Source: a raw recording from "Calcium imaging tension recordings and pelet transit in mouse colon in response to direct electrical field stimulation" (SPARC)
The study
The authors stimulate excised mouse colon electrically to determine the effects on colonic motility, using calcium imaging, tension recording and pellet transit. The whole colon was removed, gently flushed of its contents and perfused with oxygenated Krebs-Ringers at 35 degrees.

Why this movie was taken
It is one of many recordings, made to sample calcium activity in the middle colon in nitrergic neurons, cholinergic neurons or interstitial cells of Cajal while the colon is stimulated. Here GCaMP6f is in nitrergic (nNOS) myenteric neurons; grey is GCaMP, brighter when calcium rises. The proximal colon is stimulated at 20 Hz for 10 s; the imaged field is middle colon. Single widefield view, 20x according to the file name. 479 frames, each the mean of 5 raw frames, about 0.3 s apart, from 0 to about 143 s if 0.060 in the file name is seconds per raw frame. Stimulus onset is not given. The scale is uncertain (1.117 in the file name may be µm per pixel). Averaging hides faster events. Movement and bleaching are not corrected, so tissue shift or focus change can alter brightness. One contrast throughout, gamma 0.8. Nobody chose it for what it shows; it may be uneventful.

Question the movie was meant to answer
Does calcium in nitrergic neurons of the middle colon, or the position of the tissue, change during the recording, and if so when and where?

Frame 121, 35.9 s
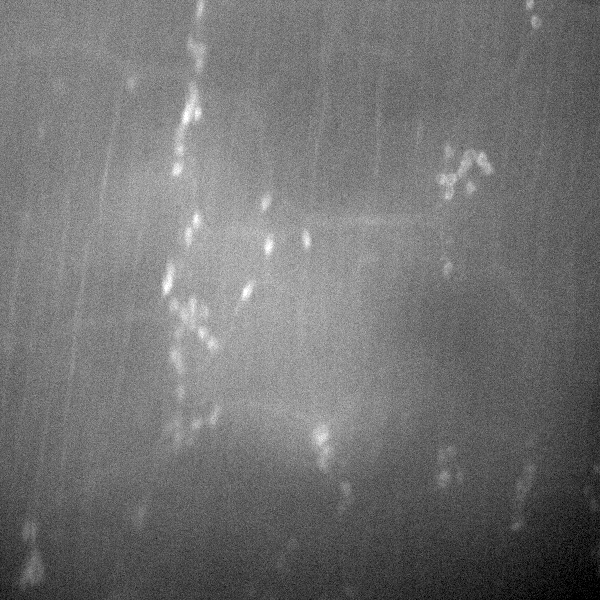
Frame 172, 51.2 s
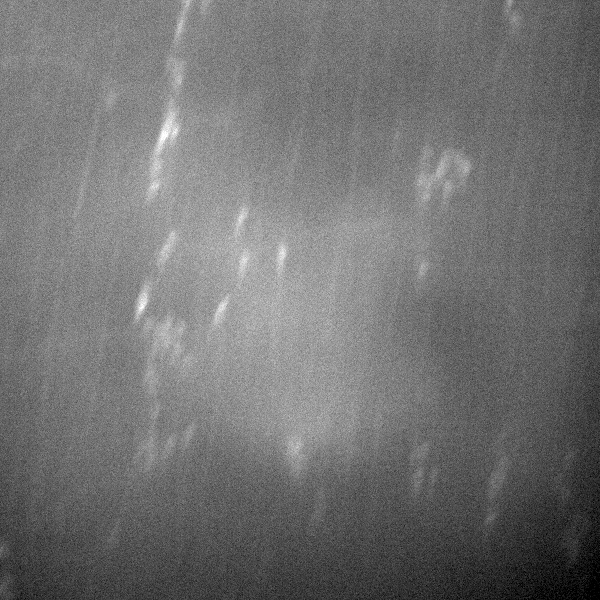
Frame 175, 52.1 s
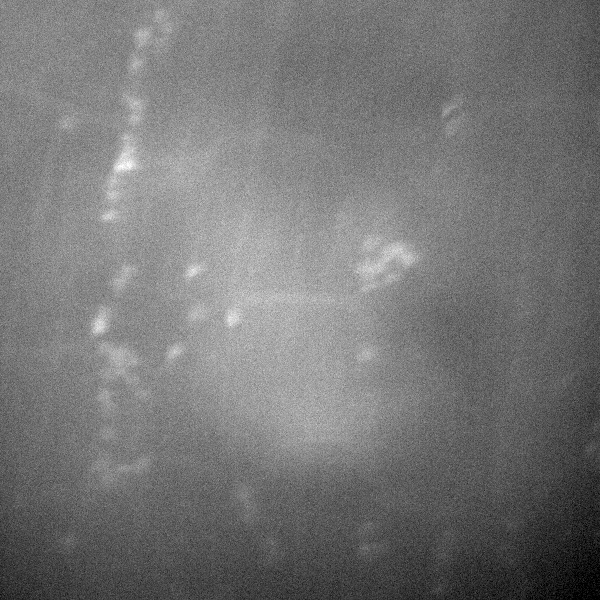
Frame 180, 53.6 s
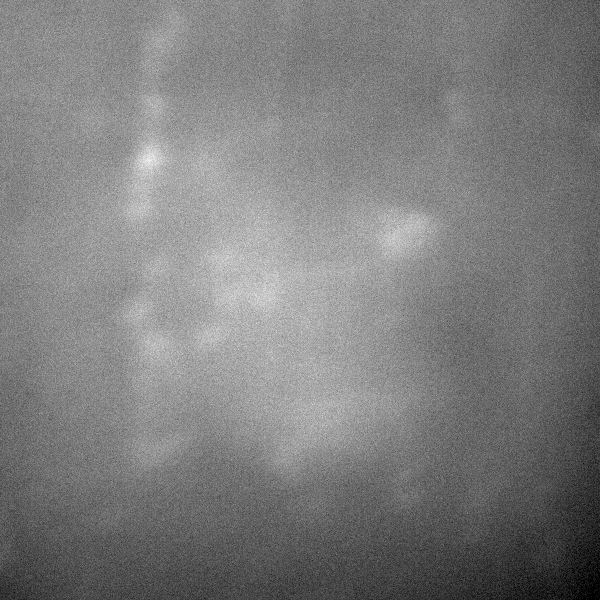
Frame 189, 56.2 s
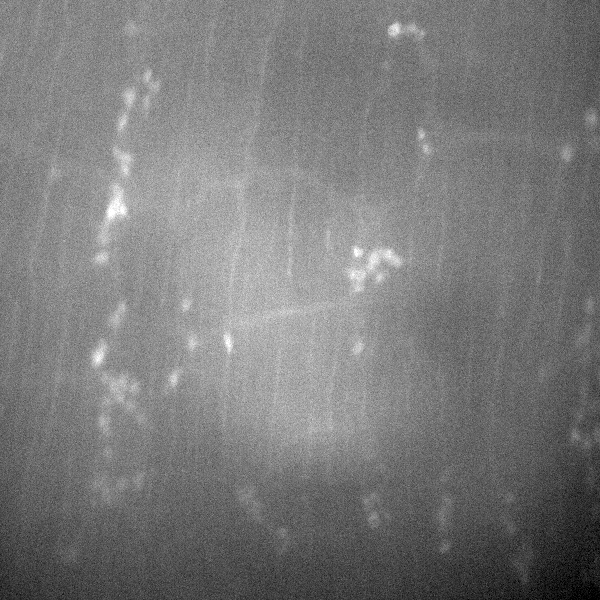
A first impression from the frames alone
Collective nitrergic calcium response occupies a pause in wall movement, and the largest movement comes only after calcium falls. Seen: many somata and the bundles brighten from about 36.5 s (bright at 40.7 s, partly at 44.9 s, mostly down at 48.8 s). The 4.5 s strokes are absent from about 38 to 50 s, and a large slide starts near 51 s. Established: nitric oxide from these neurons inhibits smooth muscle and interstitial cells. Inference: nitrergic restraint followed by contraction on release. A contraction arriving from the stimulated proximal colon, or other descending inhibition, would give the same order. The response was the intended target of the recording. The less expected parts are the complete standstill and the gap of a few seconds before movement returns.

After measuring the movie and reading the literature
Stimulated gut stops twitching, then contracts
While the upstream colon was stimulated, nitric-oxide neurons in the middle colon lit up, the gut wall nearly stopped its regular twitching for about ten seconds and contracted strongly just afterwards; in one second colon given the same stimulus, two waves of pacemaker-cell activity passed on schedule while the wall was still.

What could not be tested comes first: no blocker, tension record, stimulus mark or unstimulated movie was available, so cause and transmitter are inference.

The colon wall twitches every 4.2-5.1 nominal seconds outside the response. From about frame 124 many somata and connecting bundles brighten (half-rise frame 125; median 1.44x at frame 129; 51% of 113 brighter regions above 1.2x, but only 40 of 119 by a strict test). For about 40 frames the wall hardly moves: median 0.38 px per frame, against at least 2.2 in every comparable window. Fast movement starts at frame 171 and gives the largest excursion, though not the highest peak speed. The first reader's sequence is right. The standstill is not complete, and calcium reaches baseline only about 1 s before the slide. With 20 frames per second, as in the matching paper's Methods, the calcium window becomes the stated 10 s.

Contrast rises at frames 123-126 in 4 of 4 other neuron movies, so the response is locked to the stimulus. The standstill is not general: clear in 1 of 5 other movies, partial in 1, not shown in 2, untestable in 1; neither other nitrergic movie repeats it.

The likely source paper, PMC11937701, already reports that nearly all nitrergic neurons respond to proximal stimulation, that contraction often follows just after it, and infers relaxation for its duration. The core is therefore expected. Nitrergic restraint fits, but cholinergic neurons respond too, in one nitrergic movie movement starts during stimulation, and the paper finds nitric oxide dispensable for the contractions.

The less expected part comes from one interstitial-cell movie. If inhibition worked by stopping these pacemaker cells, their waves should vanish with the twitches. Three waves came on schedule and at usual brightness during stimulation (frames 129, 142, 156), the last two in an essentially still field. Mean speed on sharp frames was 0.32 px per frame, against 3.0-4.2 in other windows. Against this reading: the first wave carried residual movement, one earlier wave also moved little, and whole-field brightness oscillation was reduced, so deeper pacemaker cells may have been inhibited. Work in small intestine found ICC calcium insensitive to purinergic agonists and pinacidil, which offers a route; nitrergic suppression of intramuscular ICC may still contribute. A neighbouring contraction could hold the sheet taut.

Averaging five raw frames hides fast firing but cannot make a ten-second standstill or brighten still cells: still frames outside the response stay near baseline. Next: the two unopened Kit movies, then muscle and ICC calcium together under L-NNA and a P2Y1 blocker.

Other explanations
1. NO silences pacemaker ICC (first reader's route by way of interstitial cells). For: nitrergic suppression of intramuscular ICC calcium is established; whole-field brightness oscillation in Kit fell to 1.73 from 2.1-2.6 before, so out-of-focus ICC may have been reduced, though one late window is only 0.95. Against: in-focus waves do not stop or dim. About 15%.

2. Mechanical parking: a contracting neighbouring segment holds the sheet taut. For: ChAT 0129b and Kit 0210 shift during stimulation; a distal pre-contraction is reported. Against: the main field sits mid-range with little displacement (y -10 to +4 px; pre-stimulus 5-95% -23 to +25). About 20%, may coexist.

3. Natural variation of twitch size. For: Kit movement was also weak (about 1-2 px/frame) at the wave near frame 102, before stimulation. Against: no equal window in main or Kit is as quiet. About 5% in the main movie.

4. Focus or registration artefact: calcium excluded by stillness controls and new structures; standstill seen by two methods in Kit. Below 3%.

5. Contraction by release from restraint, or simply driven after the stimulus: cannot be separated. In nNOS 0923 movement began at frame 151 while contrast was still high, against a strict need for calcium to fall first.

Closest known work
Nearest: PMC11937701 (opened): same preparation, nitrergic response and contraction after EFS, relaxation inferred. Left as new: the measured twitch standstill, and ICC waves during it.
PMC5900014 (opened in passages): local EFS of mouse small intestine inhibits ICC-DMP calcium for about 2 s by NO, then it escapes; purinergic agonists and pinacidil leave ICC calcium unchanged. Offers a route for muscle inhibition with ICC spared; differs in organ, ICC class, and has no movement readout in the passages read.
PMC6416298 (opened in passages): tonic nitrergic suppression of ICC-IM calcium in proximal colon; different ICC, opposite direction to Kit 0210.
PMC7806270 (opened in passages): ICC-SM pace colon muscle at about 15/min, close to the main movie's corrected twitch rate; no neural stimulation in the passages read.
PMC7817771 (opened in passages): small-intestine contraction clusters and quiet gaps explained by slow waves crossing or missing threshold; a known idea of pacemaker without contraction, not imaged in ICC, not evoked.
PMC4639702, PMC8355373: search results only, not opened.

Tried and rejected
First registration call failed on an argument and a first batch ran out of memory; both rerun. Whole-field mean brightness rejected as a calcium readout because of motion and out-of-focus glow. Stroke phase across the pause in the main movie was tested for a hidden running pacemaker: 6.86 cycles at a drifting period, inconclusive. An impression from a check that ICC activity dropped was wrong. Kit correlation speed can be confounded by flashing, so it was repeated on sharp frames, in whole pixels, and in kymographs. Waves just after stimulation are dimmer (33.5, 35.2), during large movement and defocus; not interpreted. Soma values for frames 171-211 not interpreted. Movement was not counted wave by wave, so the earlier statement that every Kit wave comes with movement is withdrawn.

